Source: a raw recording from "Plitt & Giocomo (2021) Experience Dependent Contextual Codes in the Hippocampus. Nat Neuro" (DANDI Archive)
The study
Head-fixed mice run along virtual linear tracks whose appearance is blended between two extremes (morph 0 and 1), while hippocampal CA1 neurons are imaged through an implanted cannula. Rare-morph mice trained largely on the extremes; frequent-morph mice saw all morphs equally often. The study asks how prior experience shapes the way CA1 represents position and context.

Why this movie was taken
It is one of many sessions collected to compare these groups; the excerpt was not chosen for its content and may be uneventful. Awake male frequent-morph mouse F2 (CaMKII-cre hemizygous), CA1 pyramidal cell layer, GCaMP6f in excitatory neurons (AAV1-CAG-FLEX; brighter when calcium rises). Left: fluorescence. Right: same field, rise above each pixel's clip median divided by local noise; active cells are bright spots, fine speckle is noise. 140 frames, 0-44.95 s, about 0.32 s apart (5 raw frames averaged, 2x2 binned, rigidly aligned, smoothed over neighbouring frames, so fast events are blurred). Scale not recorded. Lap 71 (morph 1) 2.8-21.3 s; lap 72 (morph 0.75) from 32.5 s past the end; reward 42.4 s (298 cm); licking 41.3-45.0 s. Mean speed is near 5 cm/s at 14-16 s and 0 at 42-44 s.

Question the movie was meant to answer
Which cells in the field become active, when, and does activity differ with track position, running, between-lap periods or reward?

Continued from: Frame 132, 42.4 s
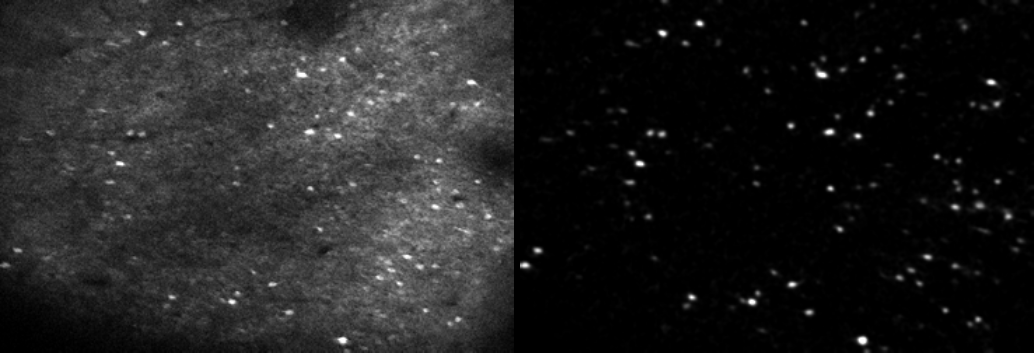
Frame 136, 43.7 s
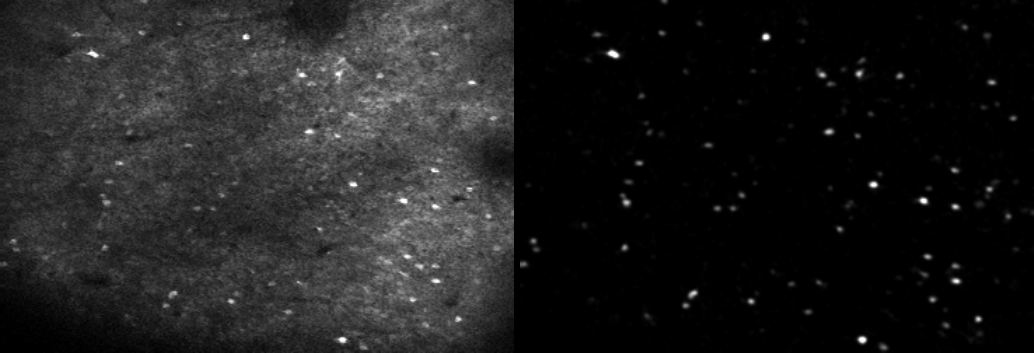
CA1 recruits a scattered cohort just after reward as the mouse comes to a standstill, then recruitment nearly stops. Cells at upper left, left of the upper dark gap, in the lower left and in the right mid-field are faint or absent at 42.4 s, begin rising at about 42.7 s and are mostly strong by 43.0 s. About 23 cells start in that window, and active cells reach about 58. Later additions are few and weak, such as two lower-left neighbours from 43.3 s, and the count falls to 40 by 43.7 s. Pre-reward cells, including the left-side pair and the two upper-left cells, fade steadily.

With position fixed since about 42.4 s, travel through place fields can hardly produce these onsets, except in cells triggered by the last few centimetres. Reward delivery, consumption, continued licking or stopping might. Awake ripples are common at reward in freely moving animals, but in head-fixed rats water delivery mainly suppressed them (PMC12303588), and the cells' persistence suggests repeated firing or slow calcium clearance.

The pattern repeats the slow stretch at 14-16 s, where a burst of recruitment as the mouse slowed, with no reward, gave way to a stall. Slowing itself is therefore a serious rival to reward as the trigger, and one delivery cannot separate them.

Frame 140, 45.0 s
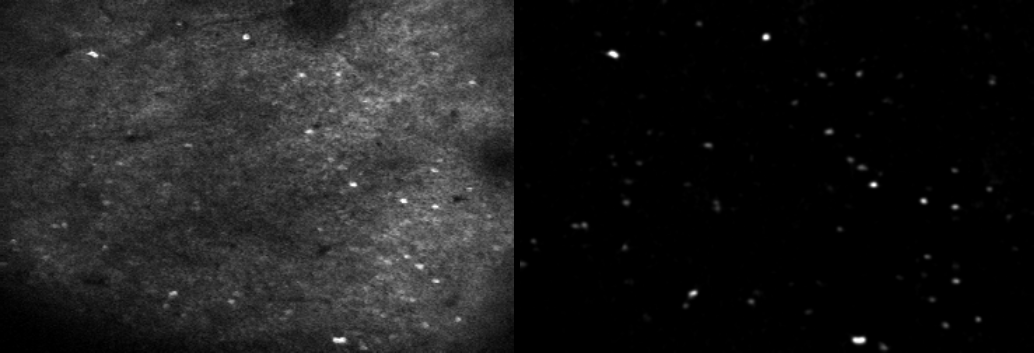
CA1 lets most of the pyramidal cells active after reward fade and recruits almost no replacements while the mouse is apparently still at the reward site and licking. Active cells halve from about 40 to 21, the fewest in the clip. Scattered right-side and lower-left cells dim steadily over 1.3 s, as calcium clears after firing tapers. The post-reward cohort splits: its upper-left member and the one left of the upper dark gap are still strong at 45.0 s, over two seconds after onset, so they probably keep firing, as place cells can do when an animal rests inside their field.

The few recruits arrive separately and are mostly weak. A neighbour touching the long-lit bottom-edge cell joins by 44.3 s, two left-side cells rise in turn by 44.3 and 44.6 s, and two adjacent mid-field cells emerge by 44.6-45.0 s.

This second slow stretch strengthens the link between low speed and slow turnover, while continued licking brings no comparable new surge. Between-lap cohorts show that track position alone cannot explain recruitment. With one pass per morph and one recorded reward, place, context and reward tuning remain unresolved.

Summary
CA1 pyramidal cells fire sparsely under strong inhibition, and GCaMP6f reports their bursts as delayed, smoothed calcium rises. Throughout the movie, about 20-60 scattered cells were active at once and were continually replaced, usually over one to a few seconds, while most of the sheet stayed dim. The set lit at 0.0 s had largely given way by 3.6 s. Handover continued along the morph 1 track. As the mouse slowed, about 39 cells switched on at 13.6-14.2 s, then recruitment nearly stalled to about 16 s, while it moved only 2 cm, and resumed by 16.5 s. Activity thinned toward the end of lap 71 (21.3 s), then grew between laps in scattered cohorts to a peak of about 59 active cells at 29.1 s, with the mouse running. It crossed the start of lap 72 (32.5 s) without surge or reset. Along morph 0.75 the active set shrank to about 24 cells by 39 s, then doubled before licking began, to 49 at 40.7 s. It reached 58 at 43.0 s, just after reward and stopping, then fell to 21 by 45.0 s with almost no new recruits.

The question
Partly. The movie shows which cells became active and when: the sets at 0.0, 16.5, 28.1, 38.2 and 45.0 s are largely different. Position: little of the activity repeated across laps. Only about one in seven cells active on lap 72 had been active on lap 71, and population patterns at matching positions were barely more alike than at mismatched ones. The same comparison between two morph 0 laps in a rare-morph mouse of the study gave clear repetition (correlation 0.48 against about zero). The few repeating cells early on the track did favour the matching stretch. Remapping between morphs, unreliable firing or few place cells could explain this; one pass each cannot decide. Between laps: activity persisted and even peaked (22-32 s), so track position alone cannot explain it. Running: turnover slowed at both low-speed stretches, 14.6-16 and 43.3-45.0 s. In this clip and four others from the study, turnover tended to be slower at lower speed, significantly in three. Reward: licking onset brought no evident surge, and the 42.7-43.0 s cohort is confounded with stopping. Reward coding and remapping are unanswered.

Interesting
1. Cells were recruited in bouts more clustered than independent firing would give. The clearest, at 13.6-14.2 s, came as the mouse slowed; another, at 42.7-43.0 s, came with stopping and reward; both were followed by a stall. Another session of this mouse shows the same burst and stall as it slows. The bouts shared almost no cells. I am fairly confident of the clustering and moderately confident of the link to slowing; brain movement during braking may add a little. Test with unrewarded stops, finer speed traces, hippocampal field potentials and faster imaging.

2. Touching cells often took turns, as in the lower-left trio (30.4-33.6 s) and upper-right group (27.2-30.1 s), which favours separate spike trains. Across the field, however, close neighbours were slightly more correlated than distant cells, not less, so local competition through inhibition is unsupported. Overlapping light from packed somata could cause the small excess; a dedicated study found no local clustering of place cells (PMC12933062). Test with neuropil-corrected, cell-resolved signals.

3. One large lower-right soma, the brightest at rest, rose once at about 14 s and took roughly ten seconds to fall halfway, while most cells faded in one to a few seconds. High GCaMP expression, poor calcium clearance or ill health could explain this; sustained firing is less likely. I am sure of the time course, not its cause. Test with a structural marker, nuclear-filling checks and repeated imaging across days.

